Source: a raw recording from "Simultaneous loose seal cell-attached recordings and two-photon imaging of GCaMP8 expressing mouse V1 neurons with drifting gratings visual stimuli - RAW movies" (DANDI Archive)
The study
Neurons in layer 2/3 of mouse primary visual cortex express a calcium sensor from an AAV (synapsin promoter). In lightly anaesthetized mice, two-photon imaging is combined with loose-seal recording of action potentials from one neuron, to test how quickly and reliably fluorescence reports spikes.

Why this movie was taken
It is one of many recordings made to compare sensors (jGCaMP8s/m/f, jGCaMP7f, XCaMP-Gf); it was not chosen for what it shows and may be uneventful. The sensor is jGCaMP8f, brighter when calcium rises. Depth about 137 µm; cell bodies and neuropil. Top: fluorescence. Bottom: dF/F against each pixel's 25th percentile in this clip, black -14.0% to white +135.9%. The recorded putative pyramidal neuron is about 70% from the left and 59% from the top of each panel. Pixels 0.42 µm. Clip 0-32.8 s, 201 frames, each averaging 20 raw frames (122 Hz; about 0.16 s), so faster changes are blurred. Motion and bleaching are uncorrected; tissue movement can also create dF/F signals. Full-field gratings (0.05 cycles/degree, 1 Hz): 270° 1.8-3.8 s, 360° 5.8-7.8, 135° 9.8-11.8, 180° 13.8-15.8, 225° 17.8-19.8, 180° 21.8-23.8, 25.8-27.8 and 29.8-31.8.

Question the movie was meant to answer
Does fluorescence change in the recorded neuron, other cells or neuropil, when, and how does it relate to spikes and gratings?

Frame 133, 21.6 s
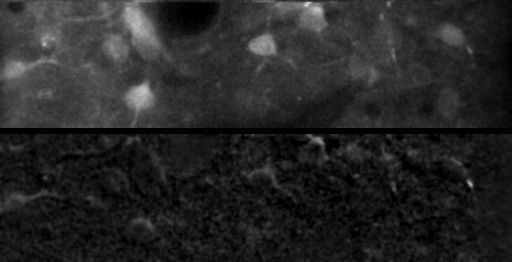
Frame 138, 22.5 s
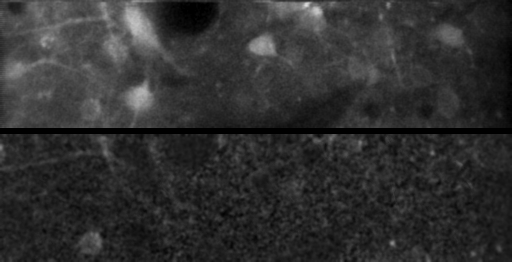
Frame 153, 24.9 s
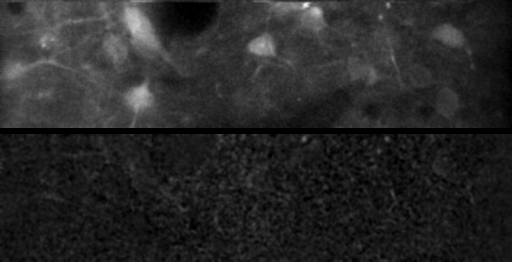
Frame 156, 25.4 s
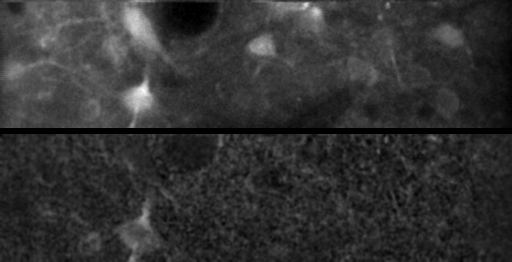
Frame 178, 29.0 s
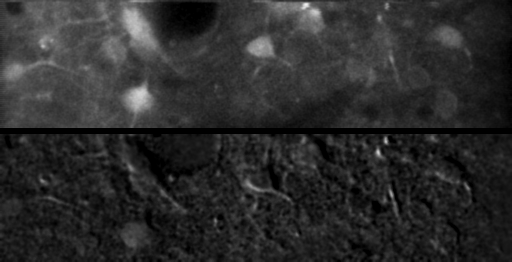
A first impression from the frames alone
One dendrite and one dim cell are recruited together in two of the 180° trials. Seen: at 22.5 s a trunk and its long thin side branch brighten as the dim round cell fills. In what looks like the same place, trunk and branch light strongly at 30.2-30.8 s while the same round cell forms a ring at 30.3-30.7 s. Both follow 180° onset, by about 0.7 s and 0.4-1.0 s. The pair did not appear clearly in the other two 180° trials, and the round cell also rose at 25.4 s before a grating. Inference: they may share an input or a stimulus-gated network state, or the dendrite may belong to the round cell; the larger second response could also mean back-propagating bursts or a local dendritic spike.

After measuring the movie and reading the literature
Dendrite and dim cell sometimes light up together
In one 33-second movie, a branching nerve-cell process lit up in three short bursts, two of them during the same moving pattern, and a nearby dim cell was active in all three, but that cell also lit up at least four other times, so the two are loosely linked at most.

What is untested comes first. No z-stack, no 122 Hz data and no other movie of this field were available, so the parent cell, delays and cause remain open. Four 180° trials cannot establish tuning.

The co-activation is real in 2 of 2 claimed trials. At 22.5-23.1 and 30.2-30.8 s one forked process lights: a trunk at the top edge, a left branch and a downward daughter. Trunk and far branch peak in the same four frames, and the branch keeps to one path, so they are probably one dendrite. Results without registration are similar. The field moved about 1.2 pixels near 29 s, so focus may inflate the second response; no burst or dendritic spike can be inferred.

The round cell joins both trials (within-trial r about 0.7), but 4 of its 8 peaks have no dendrite event, including one in a blank period. It is also active around the third 180° trial. The stimulus pairing is therefore not exclusive. Conversely, 4 of 5 dendrite peaks (3 bursts) have a cell peak within a frame (p 0.005), for a pair chosen after looking.

My preferred account, about 55%, is that both are drawn into field-wide bursts. Neuropil in the distant right half is raised at both sets of events (p 0.005 each). Measured like distant active patches, the pair's correlations (0.14, 0.18) are below the 90th percentile of this movie (0.26). Three results count against it: 17 of 21 neuropil peaks lack the dendrite; the cell was present at all 4 neuropil peaks with a dendrite event though at only 6 of 21 overall, about 0.009 by chance after merging neighbours (hand calculation); and frame 185 had only average neuropil. Some more specific shared input remains possible. That anaesthesia causes the bursts is inference; ketamine and deep isoflurane give synchronous patterns in barrel cortex.

One detail was missed. At 25.6 s the far branch reaches z 6.2 with the trunk at 1.3. The trunk-to-branch ratio is 0.57, against 2.45 or more in the strong event frames. No control path of 94 matched it at that frame, but 3.2% did at some frame. It may be a local event, a crossing process or an axial shift.

Averaging 20 raw frames could make successive events look simultaneous, single-plane imaging could hide a link or a trunk, and this excerpt is about a fifth of the recording. Smoothing and 8-bit display conversion would not make forked, path-confined events.

Coupled sibling branches, a branch event without its trunk and branch differences in spike calcium are known. The source passages read do not report this. It is one example of a known kind.

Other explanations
1) More specific shared input, or stimulus gating (about 23%). For: cell present at all 4 neuropil peaks with a dendrite event; whole dendrite seen only in 180° trials. Against: dendrite in 2 of 4 180° trials with trunk, 25.6 s starts before the grating, cell active at other directions and in a blank; the other four directions had one trial each, so no tuning test is possible.
2) Dendrite belongs to the round cell (about 10%). For: 3 of 3 dendrite bursts include the cell. Against: 4 of 8 cell peaks lack the dendrite, including z 6.7 at 12.8 s; trunk-to-cell ratio changes about sevenfold; no link seen in plane. Test needed: z-stack, cannot be run.
3) Coincidence between unrelated cells (about 9%). For: 3 bursts, selected after looking. Against: p 0.005, itself post hoc.
4) Motion or focus artefact making the events (about 3%). Against: signals survive with and without registration, with rise and decay. Axial shift may still enlarge the 30 s response.
5) Back-propagating burst or local dendritic spike behind the larger second response: cannot tell. Trunk about 3.7 times, far branch about 1.3 times its 22.5-23.1 s z peak; better trunk focus after 29 s explains this as well. Needs voltage or 122 Hz data plus z-stack; not available.
For the 25.6 s frame: local branch event, crossing axon or dendrite, or axial movement; not separable. Not likely the bright neuron's process, which fired strongly at 6-7 s without the far branch lighting.

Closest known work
Nearest: PMC6821494 (opened, passages): motor cortex L2/3 and L5; most dendritic transients coincide with global events, and a putative independent branch event in an L5 tuft with no detectable trunk signal is shown. Same: branches usually fire together, with a rare branch-only event. Differs: behaving mice, identified parent neuron, contiguous dendrite tracked. Left as new: only this instance, in anaesthetised V1 with jGCaMP8f, coincident with a cell and field-wide activity.
PMC6974354 (opened, passages): V1 layer 5; sibling branches r = 0.92, branch-specific events under 3%. Differs: awake, layer 5, soma imaged.
PMC8979587 (opened, passages): L2/3 cells; back-propagating spikes raise calcium in some branches and not in sister branches. Differs: explains silent branches, not a silent trunk.
PMC4830828 (opened, passages): anaesthesia, L2/3 barrel cortex; network synchrony under deep isoflurane, similar patterns with ketamine and urethane. Differs: cell bodies, slower sensor.
PMC10060165 (opened, passages): source; nothing on this found.

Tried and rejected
Whole side-branch ROI: another dendrite overlaps its near half, so the far part was used. Raw traces: neuropil-dominated, replaced by local-contrast and neuropil-regressed traces. My earlier comparison of ROI r = 0.30 and 0.41 with tile-pair percentiles mixed two measures; replaced by the same-measure values 0.14 and 0.18. My earlier "a ninth" of the trunk signal: replaced by the ratio 0.57 against 2.45-9.21. Trunk-to-branch delay: not measurable at 0.16 s. Tuning: not testable with four 180° trials and one of each other direction. Papers that were only listed by searches were not relied on.

